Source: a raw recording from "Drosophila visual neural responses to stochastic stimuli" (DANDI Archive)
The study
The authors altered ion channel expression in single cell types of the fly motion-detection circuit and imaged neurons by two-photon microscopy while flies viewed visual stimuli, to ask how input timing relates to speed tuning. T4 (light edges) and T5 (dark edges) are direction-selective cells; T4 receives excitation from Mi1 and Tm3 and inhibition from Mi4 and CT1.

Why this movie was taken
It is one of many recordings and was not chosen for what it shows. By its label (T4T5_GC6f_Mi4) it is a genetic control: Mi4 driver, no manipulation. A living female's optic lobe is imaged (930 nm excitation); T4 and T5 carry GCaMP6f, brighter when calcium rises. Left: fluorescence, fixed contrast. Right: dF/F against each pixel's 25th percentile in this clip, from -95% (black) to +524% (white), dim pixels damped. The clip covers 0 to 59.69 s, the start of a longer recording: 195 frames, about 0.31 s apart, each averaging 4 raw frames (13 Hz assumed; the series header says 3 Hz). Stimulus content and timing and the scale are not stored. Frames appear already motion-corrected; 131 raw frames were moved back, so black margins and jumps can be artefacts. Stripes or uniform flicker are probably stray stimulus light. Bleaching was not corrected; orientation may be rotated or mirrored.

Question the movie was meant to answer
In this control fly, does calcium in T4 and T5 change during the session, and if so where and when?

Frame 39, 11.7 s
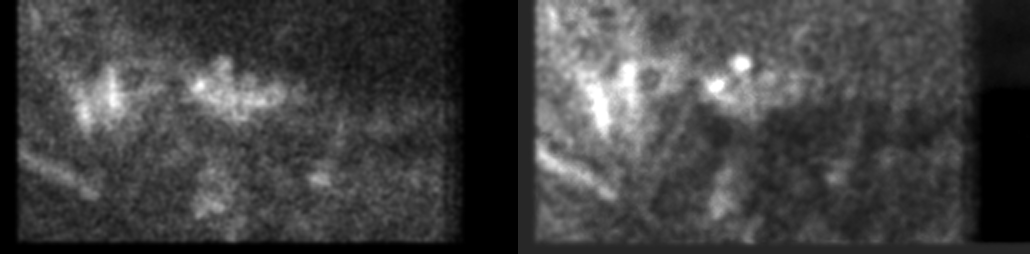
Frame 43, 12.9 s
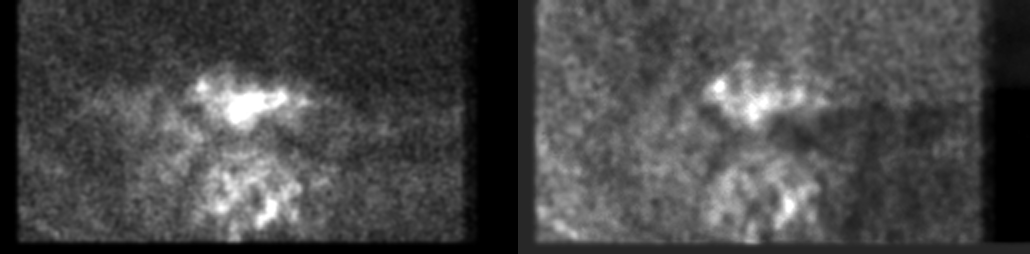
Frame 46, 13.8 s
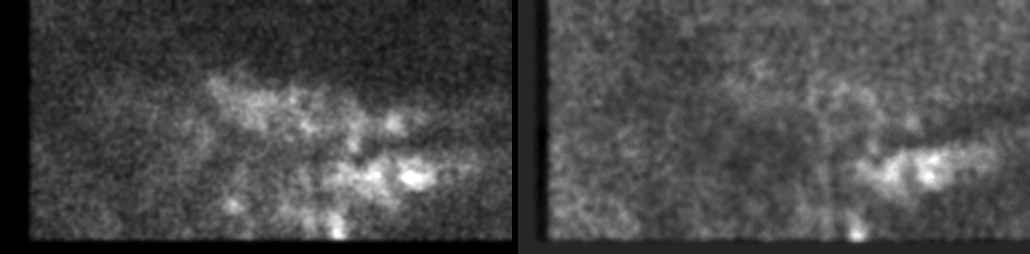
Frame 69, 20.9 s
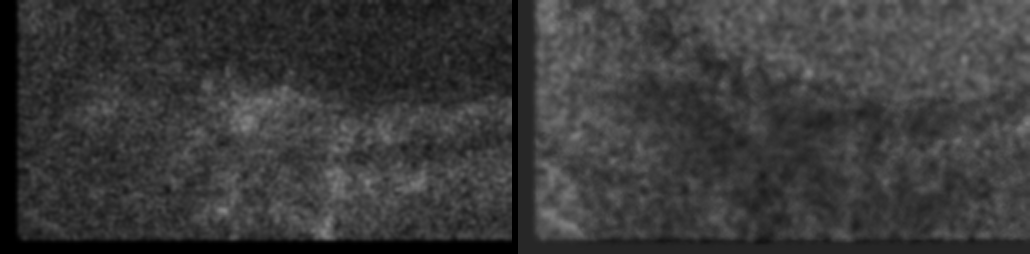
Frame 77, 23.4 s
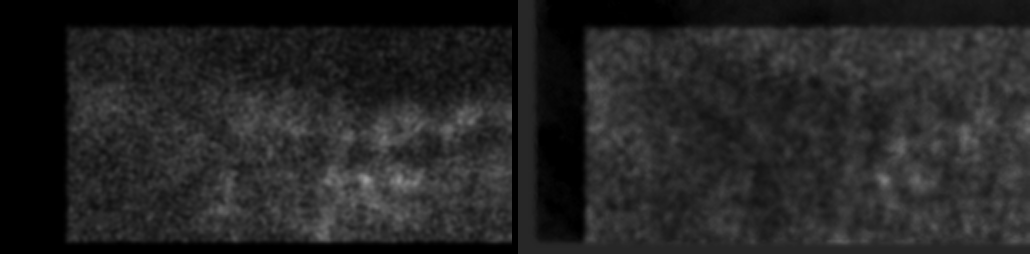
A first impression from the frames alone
Band dominance follows wave direction, not the sign of the light change. Seen: the lower band is stronger when activity runs from strand to far end (13.8 and 25.5 s), and the upper band when it runs in reverse (33.8 and 46.2 s). Each holds for one rising-light and one falling-light wave. Known: T4 and T5 with the same preferred direction end in the same lobula plate layer. Inference: the bands are two layers with opposite preferred directions, each receiving T4 and T5. The weaker band is not silent, especially the upper band at 12.9-13.5 s, so null-direction or mixed-layer signal remains. There are only two waves per direction.

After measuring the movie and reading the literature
Two bands of motion neurons prefer opposite directions
In this fly's visual brain, two neighbouring bands of motion-sensing fibres differ in which direction of travel excites them more, largely regardless of whether the light was rising or falling, as known anatomy predicts.

The decisive tests, a stimulus log and layer-specific drivers, cannot be run here, and in one of the four waves the claimed dominance is not present. What remains is a sound but ordinary result.

T4 neurons signal moving light edges, T5 moving dark edges, and their terminals are layered by preferred direction. The reader proposed that two bands here are two such layers. After stray light is removed, activity sweeps left to right near 13 and 25 s and right to left near 34 and 46 s, with light rising, falling, rising and falling. Seven of eight band-by-wave sweeps are ordered; the upper band in wave 2 is not. The band index is -0.05, -0.35, +0.58 and +0.39: three of four waves show the stated dominance, while wave 1 is a tie in which the lower band wins only in the far half. In relative terms direction separates all four waves and light polarity does not.

Processing is unlikely to have made this. Averaging four frames blurs timing but cannot reverse order or exchange bands; one plane and one excerpt limit the sample to one trial per condition. Signs persist under different stray-light scaling, shifted regions, removal of displaced frames and clipping of bright pixels. The resting ratio is stable. Movement in depth within a wave cannot be excluded.

Pixel maps give wider support with limits. Light-edge and dark-edge direction preferences agree in this fly (0.56, p=0.004; tighter windows 0.46, p=0.086), and ON-chosen pixels keep their preference for OFF. The pattern is clear in three of five other flies and not significant in two, where polarity organises the map more. Lags in epochs 1 and 3 are reversed in six of six movies, but epochs 1 and 2 fail to agree in three of six and epochs 2 and 4 fail to reverse in two of six, this movie included. Several cell parts with different timing lie in each field, which may explain it (inference).

The likeliest cause is two adjacent lobula plate layers with opposite preferences, each with ON and OFF input. Seen: band preference tied to travel order in this fly, and shared ON/OFF direction bands in four of six flies in all. Untested: layer names, visual direction, and T4 or T5 identity of any pixel. The nearest paper opened, PMC5582866, states the rule, and PMC5047565 images direction-specific sublayers. The source paper could not be read. Nothing new in principle remains, beyond a probable probe sequence for recordings whose stimulus was not stored.

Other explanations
1. Polarity sets dominance (one band T4, one T5): about 3%. Against: rising-light waves give -0.05 and +0.58, falling-light waves -0.35 and +0.39. For: polarity maps are correlated across directions in 5 of 5 other movies (0.28-0.79), above the direction correlation in rec_15982639 and rec_15982222. Polarity therefore contributes, especially there.
2. Depth drift, movement or re-registration: about 4%. Against: resting ratio stable, result unchanged without shifted frames, similar bands in three other flies. For: large shifts in wave 1. Brief movement in depth during a wave cannot be measured from one plane.
3. Order or adaptation (A always before B): about 4%. The clip ends before the band response repeats; the early repeat argues weakly against it.
4. Stray light: below 1%. Signs hold at 0-1.5x subtraction. In the other movies the dark reference lies partly inside tissue, but the three positive ones stay at 0.35-0.65.
5. Mixed compartments (dendrites, tracts, other layers) at the upper-left end: likely as a contributor to wave 1; untested.

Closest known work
Nearest opened: PMC5582866 (passages). It states, citing Maisak 2013, that T4 and T5 of one preferred direction project to the same lobula plate layer, layers 1 and 2 preferring front-to-back and back-to-front. Same rule; it used apparent-motion spots and identified layers.
- PMC5047565 (opened, passages): T4/T5 terminals activated in specific sublayers by gratings in the cardinal directions. Same kind of result; polarity not separated.
- PMC13211874 (opened, passages): ON and OFF edges in four directions used to sort T4/T5 terminals by contrast, direction and layer. Same kind of probe.
- PMC10522332 (opened, passages): similar imaging (930 nm, 6-13 Hz, three screens) and light/dark-edge sorting of T4/T5 ROIs; no layer map in the passages read.
- PMC10673857 (opened): only an imaging-methods passage was returned; not informative here.
- Maisak 2013, PMC3830704: not available; known only through citations.
Left as new: nothing of principle; only the inferred probe sequence for these unlabelled recordings.

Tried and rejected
- Lower band dominant throughout wave 1: rejected.
- First lag test returned empty lists in five of six movies through a NaN noise estimate; redone in a check.
- Stray-light half-time as a direction marker in all flies: rejected as inconsistent.
- Whole-repeat test: impossible, the clip ends at 59.7 s.
- ON-epoch amplitude split as a test in wide windows: early non-sweep activity in epoch 1 biases it (ON-chosen A pixels give OFF +0.14, B -0.45), so sweep windows were used. These were chosen after seeing the waves.
- Polarity as sole organiser: rejected for this movie only.

